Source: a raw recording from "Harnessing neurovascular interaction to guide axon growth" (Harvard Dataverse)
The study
The authors grow microvessels from human brain endothelial cells (hCMEC/D3, unlabelled) and GFP-labelled human brain pericytes in collagen/hyaluronan gels, and ask whether the vessels can guide axons. This assay concerns only the vessel barrier; no neurons or axons are described in it. Here the gel is high-hyaluronan, read from the file name as grown without flow, with no thrombin named. 4-kDa FITC-dextran is perfused through the gel, outside the vessels. Cells, dye and culture age (day 5) are inferred from the paper.

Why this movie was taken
It is one of many stage positions filmed, with or without thrombin (10 U/mL, used to disrupt the barrier), to estimate permeability. Fields from one device may overlap, and a field need not contain a lumen. Grey is 488 nm fluorescence: GFP (bright cells) and dextran (diffuse) share one channel; cells or lumens that exclude dye look dark. Single confocal plane, 39 frames 92.6 s apart, 0 to 58.7 min, 0.82 µm per pixel. Perfusion onset and pump rate are unrecorded. Contrast is fixed (gamma 0.7); images are smoothed and not registered, so gel or focus drift can move cells or take them out of plane. Horizontal seams are artefacts.

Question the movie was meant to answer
How does dextran fluorescence inside any vessel lumen compare over time with that in the surrounding gel?

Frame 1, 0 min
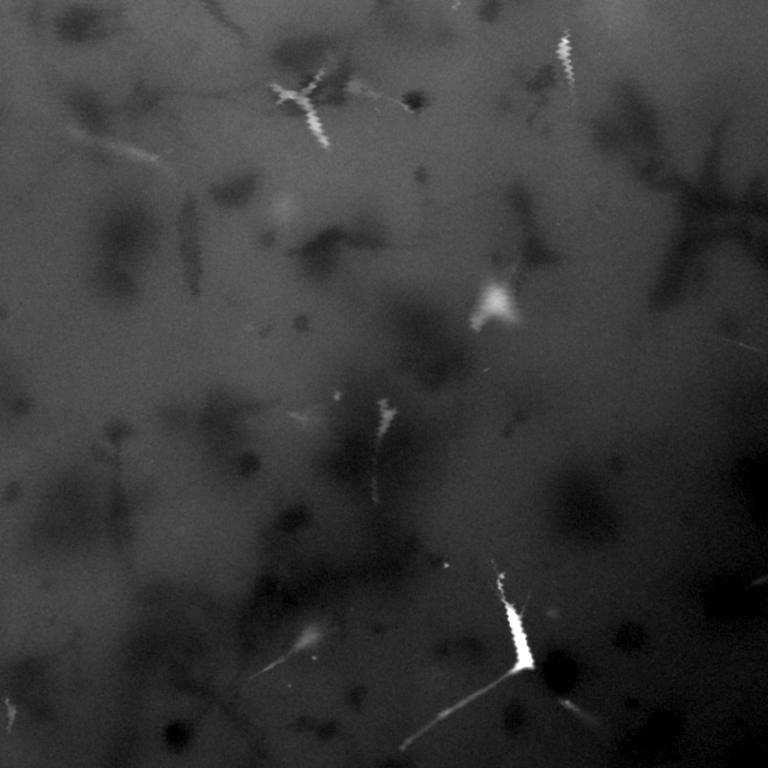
Human brain endothelial cells and pericytes share a collagen/hyaluronan gel here. The endothelial cells can join into tubes sealed by tight and adherens junctions, and in brain vessels generally, pericytes on the outer wall help stabilise that seal. Dextran of 4 kDa is small enough to diffuse readily through the hydrated gel, but intact junctions should slow its passage into a lumen. The experiment therefore tests the barrier from outside in: a tight vessel should stay darker than the surrounding gel, while a leaky one should fill towards the gel's level.

Dextran has already entered the gel but is not evenly distributed. The matrix is brightest on the side away from the most intense GFP pericyte and dims towards that cell's corner, probably because dye is still arriving, though uneven illumination could contribute. GFP pericytes are spindle-shaped or branched, some with long thin processes, so they have spread in the matrix; their saw-toothed edges are a scanning artefact. Unlabelled cells exclude dye and appear as dark, rounded or elongated shapes. One larger, branched dark structure is the best candidate for an endothelial network. Its trunk has a slightly paler core between two darker margins about 20 µm apart, which could be a lumen, a gap between two cells or a thinner part of a cell; a single plane cannot separate these. Barrier function cannot yet be judged.

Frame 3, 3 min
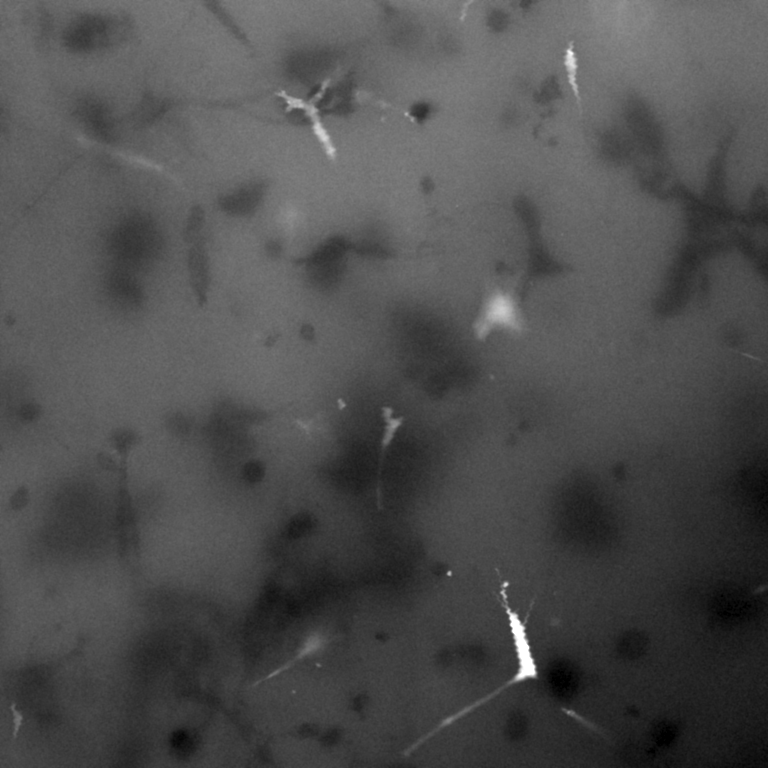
Dextran is still loading into the gel. The matrix brightens across the whole field over these three minutes, including the dim corner near the most intense GFP pericyte, where dye-excluding cells that had merged with the dark background now stand out against filling gel. This supports the earlier idea that dye was still arriving, since uneven illumination alone would not produce a steady rise, though it may still add to the remaining gradient. Diffusion of a 4-kDa dextran covers roughly a couple of hundred micrometres in this time, so diffusion, perhaps aided by perfusion flow, could account for it.

The branched candidate network brightens too, by roughly 60–70% as much as the gel beside it, and stays clearly darker. The paler core of its trunk and the darker margins rise by similar amounts, so dye is not entering the core selectively. That rise is not evidence of leakage, because dye-filled gel above and below the plane probably adds light. Pericytes and unlabelled cells keep their shapes and shift together by about 8 µm, which indicates gel or stage drift rather than migration.

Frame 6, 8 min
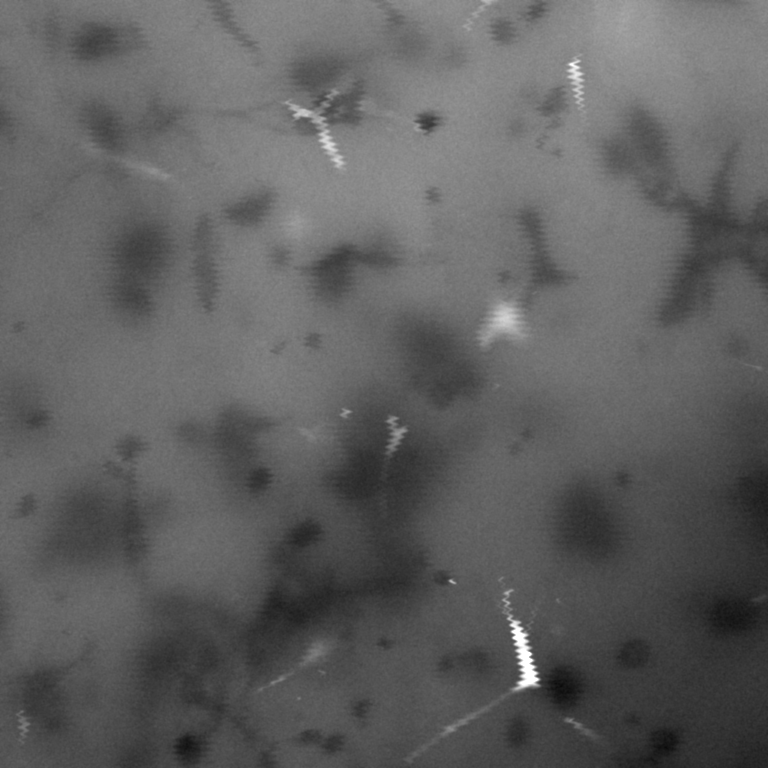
Dextran keeps accumulating in the gel, though each minute now adds less than at the start. The gain is greatest around the branched candidate network, and smaller both on the side where dye was already plentiful and in the lagging corner beyond the most intense pericyte. That pattern fits dye spreading across the field from one side, with uneven illumination possibly adding to the remaining gradient.

The branched candidate network also lightens, but by only about two-thirds as much as the gel beside it, so it continues to exclude dye. An intact endothelial barrier would do this, but so would solid cell bodies. The trunk's paler core is still visible between its darker margins, and the two lighten together, so it is not filling towards the gel's level. The shared rise could still be out-of-focus dextran.

Pericytes and unlabelled cells keep their arrangement while shifting together by about 8 µm, so drift continues without evident migration. Some thin pericyte processes fade, probably through rising dextran background, slight defocus and stronger scan jitter rather than retraction.

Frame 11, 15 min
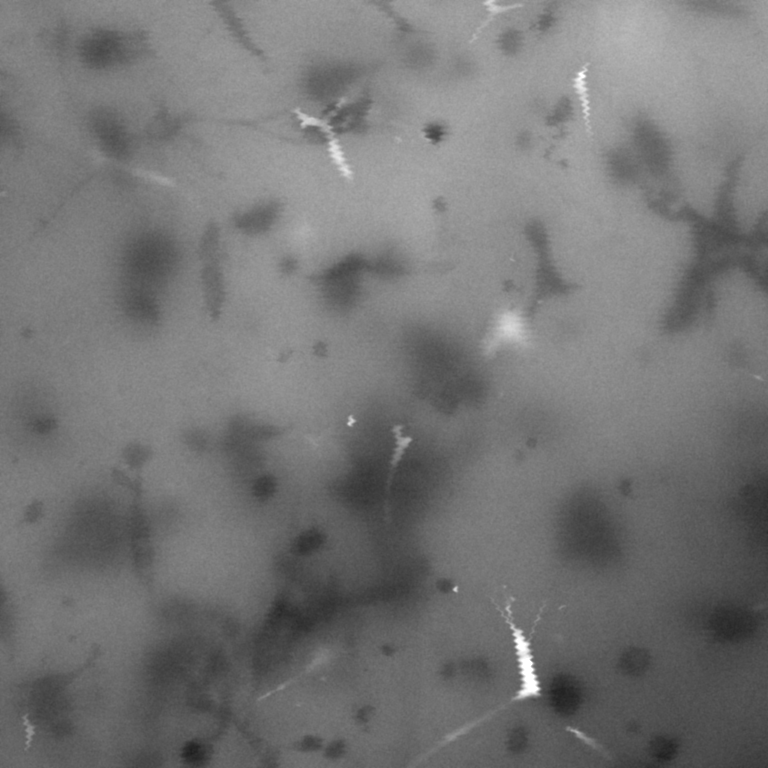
Dextran is still loading into the gel. The matrix brightens gradually through these seven minutes with no sudden step: the gel beside the branched candidate network gains a little under a third, while the dim corner beyond the most intense pericyte nearly doubles its signal but stays behind. The gel is therefore not yet at a plateau, and dye is probably still arriving from the brighter side.

The branched candidate network lightens but keeps its dark outline, with no dye front moving along it. Its trunk's paler core and darker margins again rise together, and the core still reaches only about half the gel's level. The isolated spindle-shaped unlabelled cell beside the blurred pericyte, which is unlikely to hold a perfusable lumen, lightens at least as much. That favours out-of-focus dextran, rather than leakage across junctions, as the source of the network's rise, although slow entry cannot be excluded.

Fine processes at the tip of the most intense pericyte are visible again, which supports the earlier reading that their fading was not retraction. Pericytes and unlabelled cells again shift together by roughly 8 µm, with no clear migration or shape change.

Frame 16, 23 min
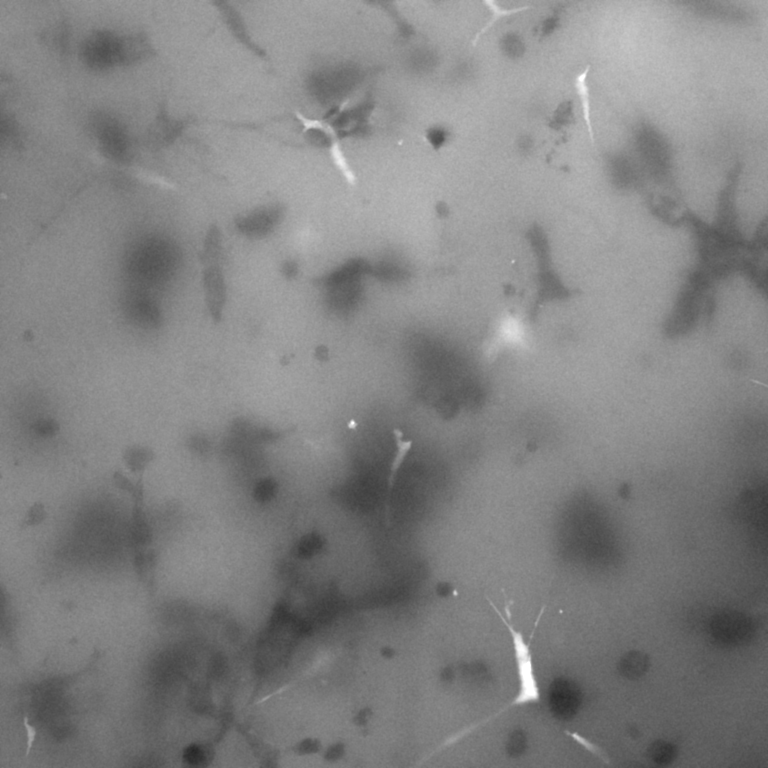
Dextran is still entering the gel, and the lagging side is now catching up: the matrix beside the branched candidate network gains only about a sixth over eight minutes, whereas the corner beyond the most intense pericyte gains about a third yet remains dimmest. The gel is moving towards a plateau on its better-filled side first, as expected if dye is still spreading across the field.

The branched candidate network still excludes dye along its arms. Where one arm joins neighbouring unlabelled cells, a lighter pocket about 8 µm across with a dark rim is now distinct; it was already faintly visible by 9 min. The pocket lightens in proportion to the gel rather than starting dark and catching up, so it shows no delayed leakage and could be gel enclosed between cell processes. A vacuole or a small lumen remains possible. The trunk's paler core is becoming harder to tell from its margins.

The most intense pericyte shows straight, fine processes fanning from its tip, a clearer view rather than new growth. Another pericyte curves around a dark, unlabelled cell, possibly a pericyte–endothelial contact, though one plane cannot confirm touching. The shared drift is smaller, about 3 µm, with no evident migration.

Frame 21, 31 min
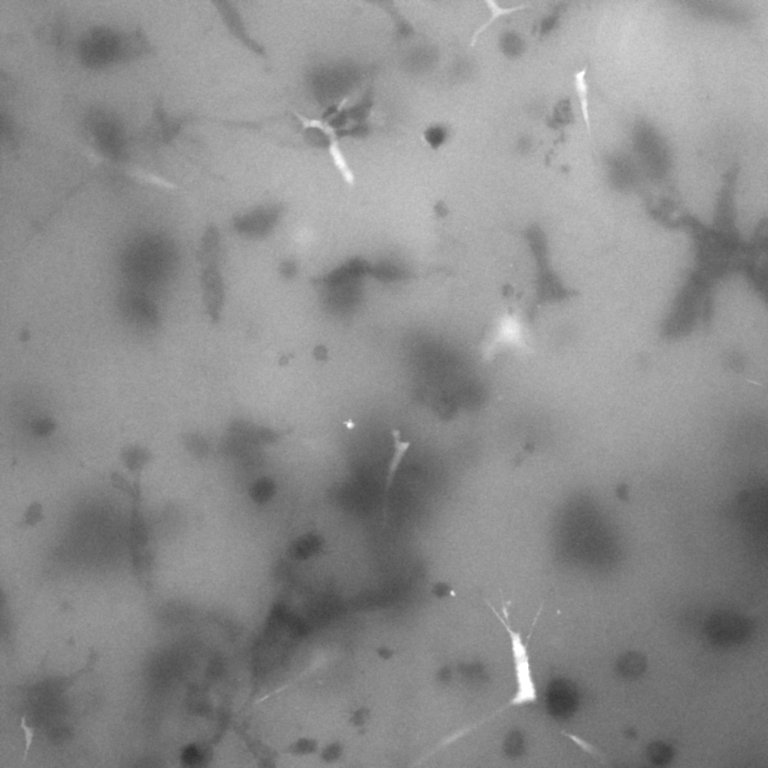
Dextran is now spreading into the part of the gel that lagged, while the better-filled side changes little. Over these eight minutes the corner beyond the most intense pericyte gains nearly a quarter and the best-filled gel less than a tenth, though the corner stays dimmest. Later filling on the far side fits dye diffusing down a concentration gradient towards a plateau. Fixed uneven illumination could still explain part of the remaining dimness, but not the rise.

The branched candidate network stays darker than the adjacent gel along all its arms. The small pocket at its junction keeps its dark rim and lightens only in step with the gel, so it shows no delayed filling. The trunk's paler core has nearly merged with its margins, the opposite of what progressive filling with dye would do; a small focal shift into a solid part of the cell, or past the lumen, would explain it. Isolated unlabelled cells also remain dark, as expected if intact plasma membranes keep dextran out. The network's darkness therefore still cannot distinguish a sealed lumen from solid cell bodies.

Pericytes keep their shapes, including the fine processes at the brightest cell's tip. The shared drift is only about 2 µm and has turned back sideways, with no evident migration.

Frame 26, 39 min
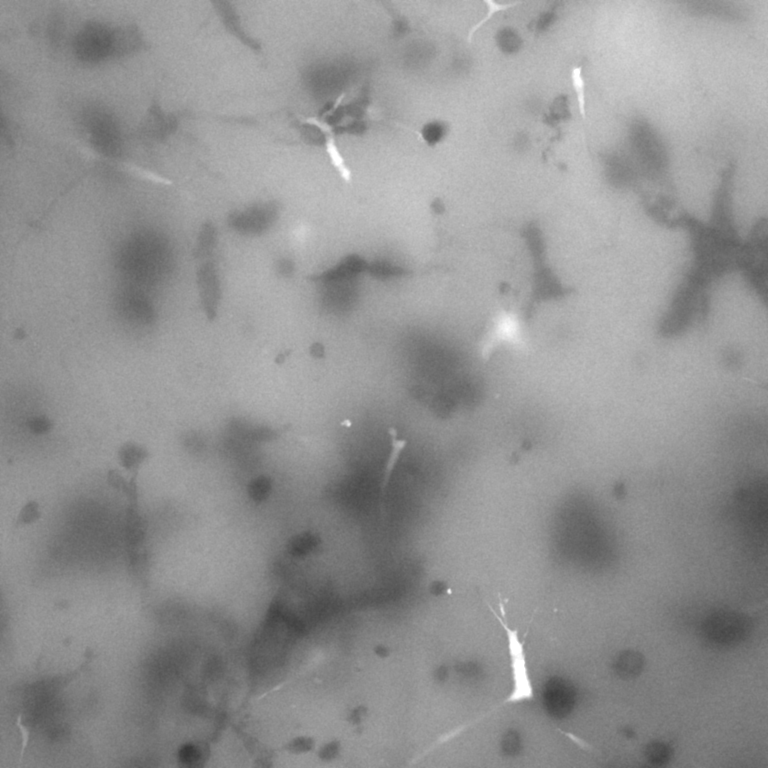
Dextran is close to a plateau on the better-filled side of the gel, which gains only about 5% over eight minutes, but it is still filling the far side. The matrix beside the most intense pericyte gains roughly a tenth and the corner beyond it about a sixth, so a real dye gradient persists there, perhaps with uneven illumination added. The branched candidate network stays darker than the nearby gel along its arms, at a nearly constant fraction of the gel's level. With the outside level beside it steadying, slow leakage into a lumen should now show as the dark interior catching up, but no catch-up is visible. The trunk's paler core can no longer be told from its margins, and no lumen has been confirmed.

Near the pericyte that curves around a dark cell, a fine GFP process is visible beside the round, dye-excluding cell. A faint, beaded process lay in the same place in the first minutes and was then lost, so it has probably returned to focus rather than grown. One fine process at the brightest pericyte's tip fades meanwhile, which a small focal shift also explains better than retraction. Cells otherwise keep their arrangement, with a shared drift of about 3 µm.

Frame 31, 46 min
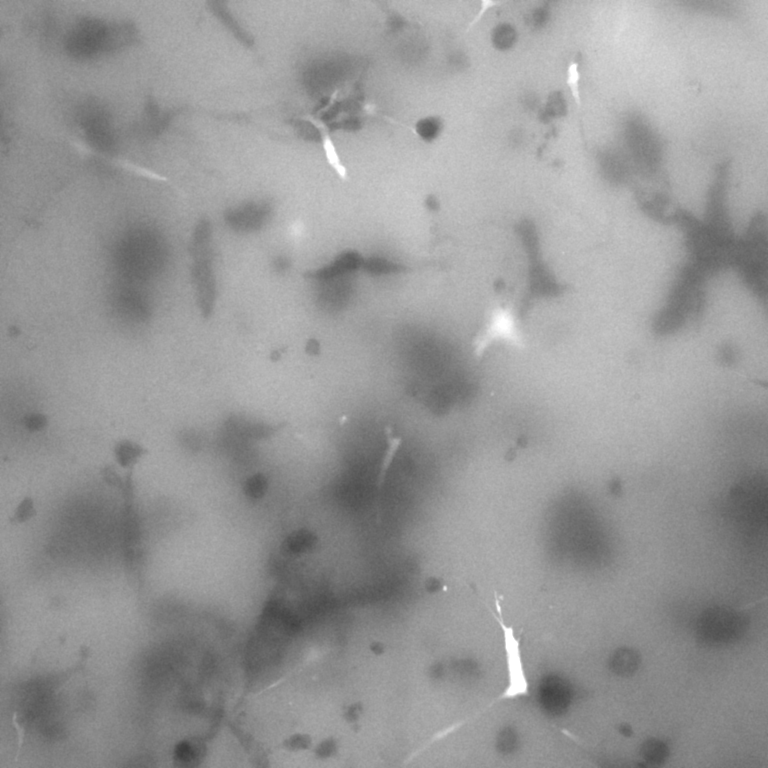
Dextran finishes loading the far side of the gel: the corner beyond the most intense pericyte gains about another tenth over these seven minutes and nears its plateau, while the better-filled side rises only a few percent. With the level outside the branched candidate network nearly steady, a leaky lumen should keep gaining on the gel, yet the network stays darker along all its arms, at the same fraction of the gel's level. Its junctional pocket loses contrast rather than brightening. Isolated unlabelled cells stay just as distinctly dark, so exclusion by solid cell bodies remains as good an explanation as a sealed barrier.

The blurred pericyte now resolves into a body with short arms, and the process beside the round, dye-excluding cell looks more continuous, running back to a bright spot at the edge of the neighbouring dark cluster. Side processes at the brightest pericyte's tip fade further. A tapering pericyte near the network shows a thin, dye-excluding extension of its tail that ends close to the network's rounded lobes. These opposite changes in separate cells support a small focal shift, probably with gel tilt or deformation, over coordinated outgrowth and retraction. Cells otherwise keep their arrangement, drifting together by roughly 4 µm.

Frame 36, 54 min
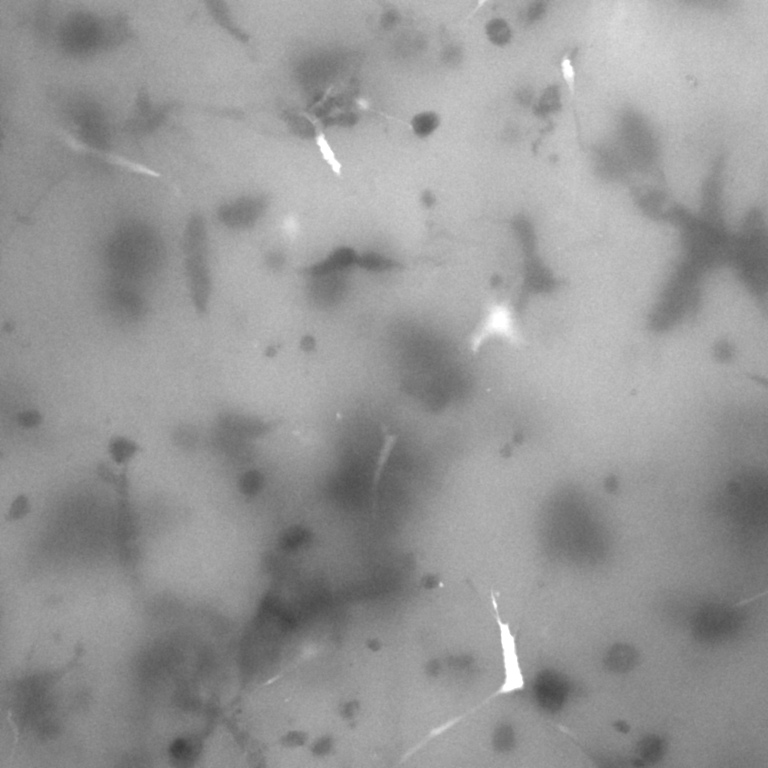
Dextran outside the cells is now steady: the matrix changes by no more than about 3% over eight minutes. The corner beyond the most intense pericyte remains clearly dimmer even so, which points to uneven illumination or a standing gradient more than to dye still arriving.

The branched candidate network is still distinctly darker than this filled gel, and its junctional pocket is losing focus rather than filling. Free 4-kDa dextran should cross tens of micrometres in seconds, so if the dark arms contained a freely leaky lumen, it should have filled long ago. Even an ordinary hCMEC/D3 layer may be too permeable to hold dye back this long: one chip model measured 15 × 10⁻⁶ cm/s for a larger, 10-kDa dextran [PMC6584314], which would equilibrate a closed lumen 20 µm wide in about half a minute. The arms are therefore more likely solid cells or unlumenised cords, unless the wall here is far tighter than that; the equally persistent darkness of isolated cells fits this but does not prove it.

The central pericyte's trailing process and the long process trailing from the base of the brightest pericyte look more continuous, while the latter's tip side processes fade further. With a shared drift of about 5 µm, small focal shifts remain likelier than growth or retraction.

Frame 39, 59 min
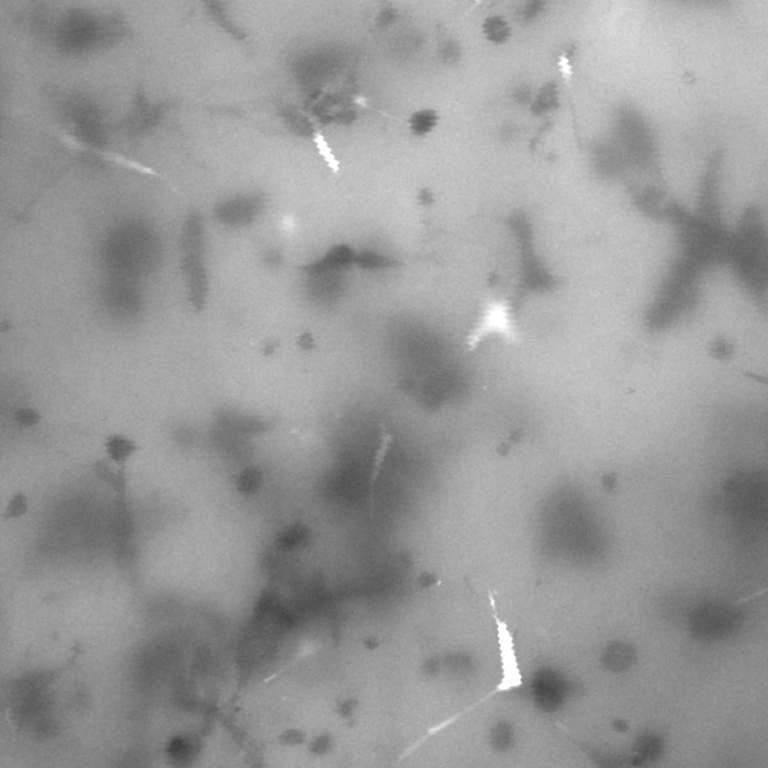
Dextran in the gel holds at its plateau: over these last five minutes the matrix rises by only about 1–3%, and the corner beyond the most intense pericyte stays clearly dimmer. The branched candidate network also remains darker than the gel along its arms, at an unchanged fraction of the gel's level, so no delayed dye entry appears by the end of the hour. Its junctional pocket is now barely resolved, so it can no longer report filling.

The field therefore gives no visible evidence of leakage, but it does not establish a tight barrier either. Isolated unlabelled cells stay dark as well, as expected of intact plasma membranes. Neither the pocket nor the paler core seen early in the trunk was confirmed as a lumen, so no filling could be compared with the gel. A permeability estimate would need a confirmed lumen, with out-of-focus dextran accounted for.

Pericytes keep their shapes and positions, apart from a shared drift of about 3 µm. The fine process toward the round, dye-excluding cell looks fainter as scan jitter returns, so this is probably not retraction.

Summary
Unlabelled cells, probably endothelial, share a high-hyaluronan gel with spread GFP pericytes. The gel lets 4-kDa dextran spread, whereas plasma membranes and sealed junctions should exclude or slow it. At 0 min the dye was already present but uneven, dimmest beyond the most intense pericyte. Filling then swept across the field: the gel reached half its final level after about 1 min on the side farthest from that pericyte, 4 min beside the branched candidate network, 14 min beside the most intense pericyte and 18 min in the corner beyond it, as expected if dye was diffusing over several hundred micrometres. The better-filled side was near its plateau by about 39 min and the corner only by about 46 min; both were steady from 54 to 59 min. That corner stayed clearly dimmer, probably in part through uneven illumination, because it is also dimmest in two other fields of the same series. The candidate network lightened with the gel but stayed darker throughout, as did isolated unlabelled cells. Pericytes kept their overall forms. The cells' shared displacement, about 28 µm at its greatest, began to reverse between 23 and 28 min and differed across the field, which fits drift with gel deformation rather than migration. Fine processes appeared and faded, probably through focal shifts and scan jitter.

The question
This movie answers only partly: it shows the gel side, but no confirmed lumen to compare with it. The candidate network's lower arm gains about 60–70% as much signal as nearby gel during filling, and from about 15 min it holds an almost constant fraction of the gel's level, without a visible dye front or late catch-up. An isolated spindle-shaped cell rises at least as steeply, so out-of-focus dextran is the simplest source. The closest thing to a lumen is a slightly paler core between two darker margins in the network's trunk, visible for about the first 25 min. It rises in parallel with its margins, reaches only half the gel's level, and merges with them by 39 min as focus shifts, so it does not report filling. A freely leaky lumen is unlikely in the dark arms. Solid cells or unlumenised cords are more likely than a sealed vessel, because one hCMEC/D3 chip let 10-kDa dextran cross at 15 × 10⁻⁶ cm/s [PMC6584314], enough to equilibrate a closed lumen 20 µm wide in about half a minute. A much tighter wall here cannot be excluded. The movie yields no reliable permeability and, alone, no thrombin effect.

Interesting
1. One pericyte curves around a lobed, dye-excluding cluster, and a fine GFP process runs from the cluster's edge to a nearby round cell (faint at 0–3 min, clearest at 46–54 min). Another pericyte's tail continues as a thin, dye-excluding line towards the network's rounded lobes, seen from about 39 min. These could be early pericyte recruitment or chance overlap. Confidence in contact is low to moderate; test with z-stacks, CD31 and basement-membrane staining, and long-term tracking.

2. The junction between the network and neighbouring cells holds a lighter pocket about 8 µm across with a dark rim, visible by 9 min, clearest to about 31 min and barely resolved by 59 min. To 31 min it lightens in proportion to the gel, which favours gel enclosed between processes, though a vacuole or small lumen is possible. Confidence in the pocket is good, but in its identity low. Test with z-stacks, apical podocalyxin and ZO-1 staining, and a second dye perfused inside vessels.

3. Small, rounded dark bodies cluster between the tapering pericyte and the network, with ring-like detail at 31 min, and persist all hour. They could be fragments from dying or regressing endothelium, or a beaded process cut by the plane. Confidence is low; test with annexin V, cleaved caspase-3 and a membrane dye.

